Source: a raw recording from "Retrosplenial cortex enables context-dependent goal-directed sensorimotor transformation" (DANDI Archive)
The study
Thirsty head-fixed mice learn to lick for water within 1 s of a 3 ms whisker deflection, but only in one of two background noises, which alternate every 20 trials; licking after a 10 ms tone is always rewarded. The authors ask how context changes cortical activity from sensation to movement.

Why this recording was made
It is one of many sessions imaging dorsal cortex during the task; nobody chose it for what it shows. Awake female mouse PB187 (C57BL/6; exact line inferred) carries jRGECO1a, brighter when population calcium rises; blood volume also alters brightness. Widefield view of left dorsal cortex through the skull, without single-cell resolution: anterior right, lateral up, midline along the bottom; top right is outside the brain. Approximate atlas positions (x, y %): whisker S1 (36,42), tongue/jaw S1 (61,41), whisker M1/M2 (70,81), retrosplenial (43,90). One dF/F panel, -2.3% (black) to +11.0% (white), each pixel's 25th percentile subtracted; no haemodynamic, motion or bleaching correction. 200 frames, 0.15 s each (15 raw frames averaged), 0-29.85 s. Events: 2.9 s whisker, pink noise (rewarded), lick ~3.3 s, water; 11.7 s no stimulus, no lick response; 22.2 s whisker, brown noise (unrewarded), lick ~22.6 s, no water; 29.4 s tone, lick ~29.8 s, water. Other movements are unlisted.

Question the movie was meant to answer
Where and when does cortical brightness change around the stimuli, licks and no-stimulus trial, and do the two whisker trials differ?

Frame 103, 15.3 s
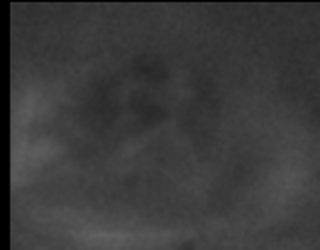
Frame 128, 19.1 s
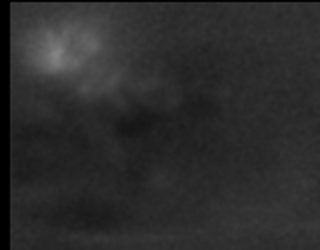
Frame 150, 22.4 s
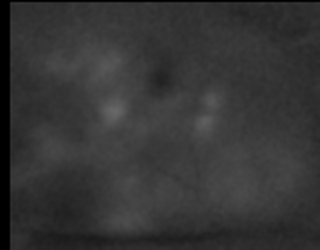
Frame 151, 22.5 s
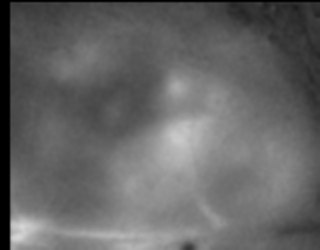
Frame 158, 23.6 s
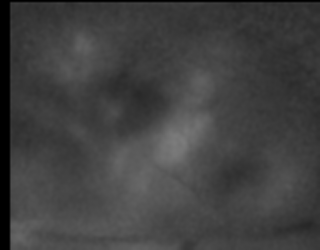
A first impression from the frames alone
Compact, sharp-edged silences recur in posterior cortex while neighbouring areas stay active. Seen: a rounded posterior area falls to or below the scale at 11.7-12.0, 25.7-26.0 and 27.3-28.8 s. At 28.1 s it is almost a filled disc with clear edges, while the patch just lateral to it and face cortex are active. Entry and exit can take one or two frames, and the exact site shifts between episodes. Established: awake cortex can show local pauses in firing, and blood-volume changes usually take longer. Inference: one cortical area may enter a local off-state while the rest stays awake. The size, sharp edge and shifting site are not explained by the task.

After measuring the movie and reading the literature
Single cortical areas briefly dim in awake mice
In four recordings from three awake mice, the calcium signal of a back-of-brain area, probably visual cortex, repeatedly dropped for 0.15 to 1 second, often while most of the imaged cortex did not, probably a swing of ordinary resting activity, though a true local pause could not be tested.

No spikes, eye video or same-mouse control channel are available, so whether these events are pauses in firing, and what causes them, is untested. What is seen is a dip in calcium-indicator brightness.

The dark patches are real. In the main movie a posterior area, probably visual cortex (V1) by position, falls below -1% and below the rest of cortex in five runs from 11.7 to 28.65 s. Across four jRGECO1a movies from three mice there are 30 such runs, all 0.15-1.05 s long; 20 of 30 include a fall of at least 2% in one 0.15 s frame, and 20 of 30 occur without a drop of the cortical median beyond -0.5%. In the other 10 the dip is part of something wider.

Some of the original description needs correcting. Clipping flattens and sharpens the disc in three main-movie runs. Posterior cortex is not special: face, barrel and retrosplenial regions dip too. Averaged dark territory agrees across movies (IoU 0.75-0.88) but single runs agree only moderately (0.37-0.56), so the area border is a property of the average.

Could processing have made it? Averaging 15 frames can hide or alias rhythms above 3.3 Hz and blurs onset, and the 25th-percentile baseline guarantees negative values; but dips persist with a median baseline. Four 30 s excerpts cannot give a session rate.

Blood volume is unlikely: fast onset, sub-second reversal, no disc in the one tdTomato mouse, where inserted 2% discs were found at 6 of 6 times (1.5% only weakly). Corner motion is not raised in the jRGECO1a movies.

Is it a local off-state? The evidence is mixed. For: dips of at least 2% outnumber equally large brightenings in 3 of 4 movies. Against: no consistent negative skew, rebound beyond surrogates in 0 of 4 movies, and more-than-chance coupling with barrel and face cortex; only 27-50% of V1-dip frames lack a dip in four other sampled regions. I favour ordinary area-organised fluctuations.

The source paper, as far as searched, does not describe these events. Nearest known is PMC7758730: low-frequency widefield fluctuations in task mice, validated against V1 spiking but mainly global. Local awake waves (PMC10015011), V1 5-Hz bouts (PMC12894671) and local sleep (cited in PMC12632314) are also known. What remains new is the counted single-event, area-sized dips; my literature search was limited. This is a repeatable case of a known kind.

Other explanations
1. True local off-period ('local sleep'): one area pauses nearly all-or-none. For: abrupt, compact, sub-second, dark excess in 3 of 4 movies at 2%. Against: no consistent negative skew, no excess rebound, coupling to other areas; no spikes; sleep pressure unknown. About 0.17 (a subset of the neuronal explanation). Untested.

2. Visual or arousal trigger (eye closure, saccade, whisking, pupil). For: V1 is the site studied and arousal acts differently on each area (PMC5883328). Against: face and barrel cortex show the same at other times. About 0.15. Untested: no eye data here.

3. Under-sampled 3-6 Hz V1 oscillation. For: 0.15 s frames cannot resolve it (Nyquist 3.3 Hz); spontaneous V1 5-Hz bouts are known (PMC12894671). Against: many dips last 0.45-1.05 s. About 0.1, short dips only. Untested.

4. Blood volume. For: uncorrected data; vessels visible; control is one different mouse; its 1.5% insertion was only weakly detected. Against: onset in one frame, sub-second reversal, no vessel outline, no tdTomato disc. About 0.04.

5. Movement, light leak or display artefact. Clipping exaggerates edges and flatness, but dips recur under four display scales and corner motion is not raised in the jRGECO1a movies. About 0.02.

6. Baseline artefact. The 25th-percentile baseline makes a quarter of samples negative by construction; with a median baseline dips remain (7, 13, 13, 17 runs beyond 1%), so it explains the sign, not the events.

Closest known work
NEAREST: PMC7758730 (Jacobs 2020, opened at passages): widefield low-frequency fluctuations in task mice, validated against V1 spiking (muscimol: up to 81% of 3-6 Hz signal local); state change predominantly global and tied to disengagement. Same: fluctuating local population signal in awake task mice. Left as new: single-event, area-sized sub-second dips in a median-subtracted map, counted in 3 mice.

PMC10015011 (opened at passages): awake mouse voltage imaging has more local complex waves and fewer hemisphere-wide ones. Differs: phase patterns, not area-bounded calcium dips.

PMC12894671 (opened at passages): spontaneous V1 and RSC 5-Hz bouts, median 540 ms. Differs: faster, oscillatory, voltage.

PMC5883328 (opened at passages): arousal affects V1, A1, S1b and LM differently. A mechanism, no discs.

PMC12632314 (preprint, opened at passages): induces local off-periods in awake mice and cites Vyazovskiy 2011 for spontaneous local sleep after prolonged wakefulness. PMC5593855 (abstract only) summarises that rat result: brief multi-unit silences in local populations while awake. Same idea; differs in spikes and sleep deprivation.

PMC5444901 (abstract only): up/down transitions in quiet wakefulness, described as large scale.

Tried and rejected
Rebound against phase-randomised surrogates: beyond the 5-95% range in 0 of 4 jRGECO1a movies. Consistent negative skew: not found. My earlier idea that dips simply mirror brightenings: weakened, since dark exceeds bright at 2% in 3 of 4 movies. Same border in every event: rejected; only averages agree. Consistent quiet-state restriction: 3 of 4 movies. Motion link: none in jRGECO1a movies. rec_16214071 as a repeat: rejected, dips mostly in laser windows. Frame-79 onset coincides with the 11.7 s no-stimulus trial, but the other episodes have no listed event, so no time-locking is claimed. The mm in a check assume 13.9 um/px and are not relied on.

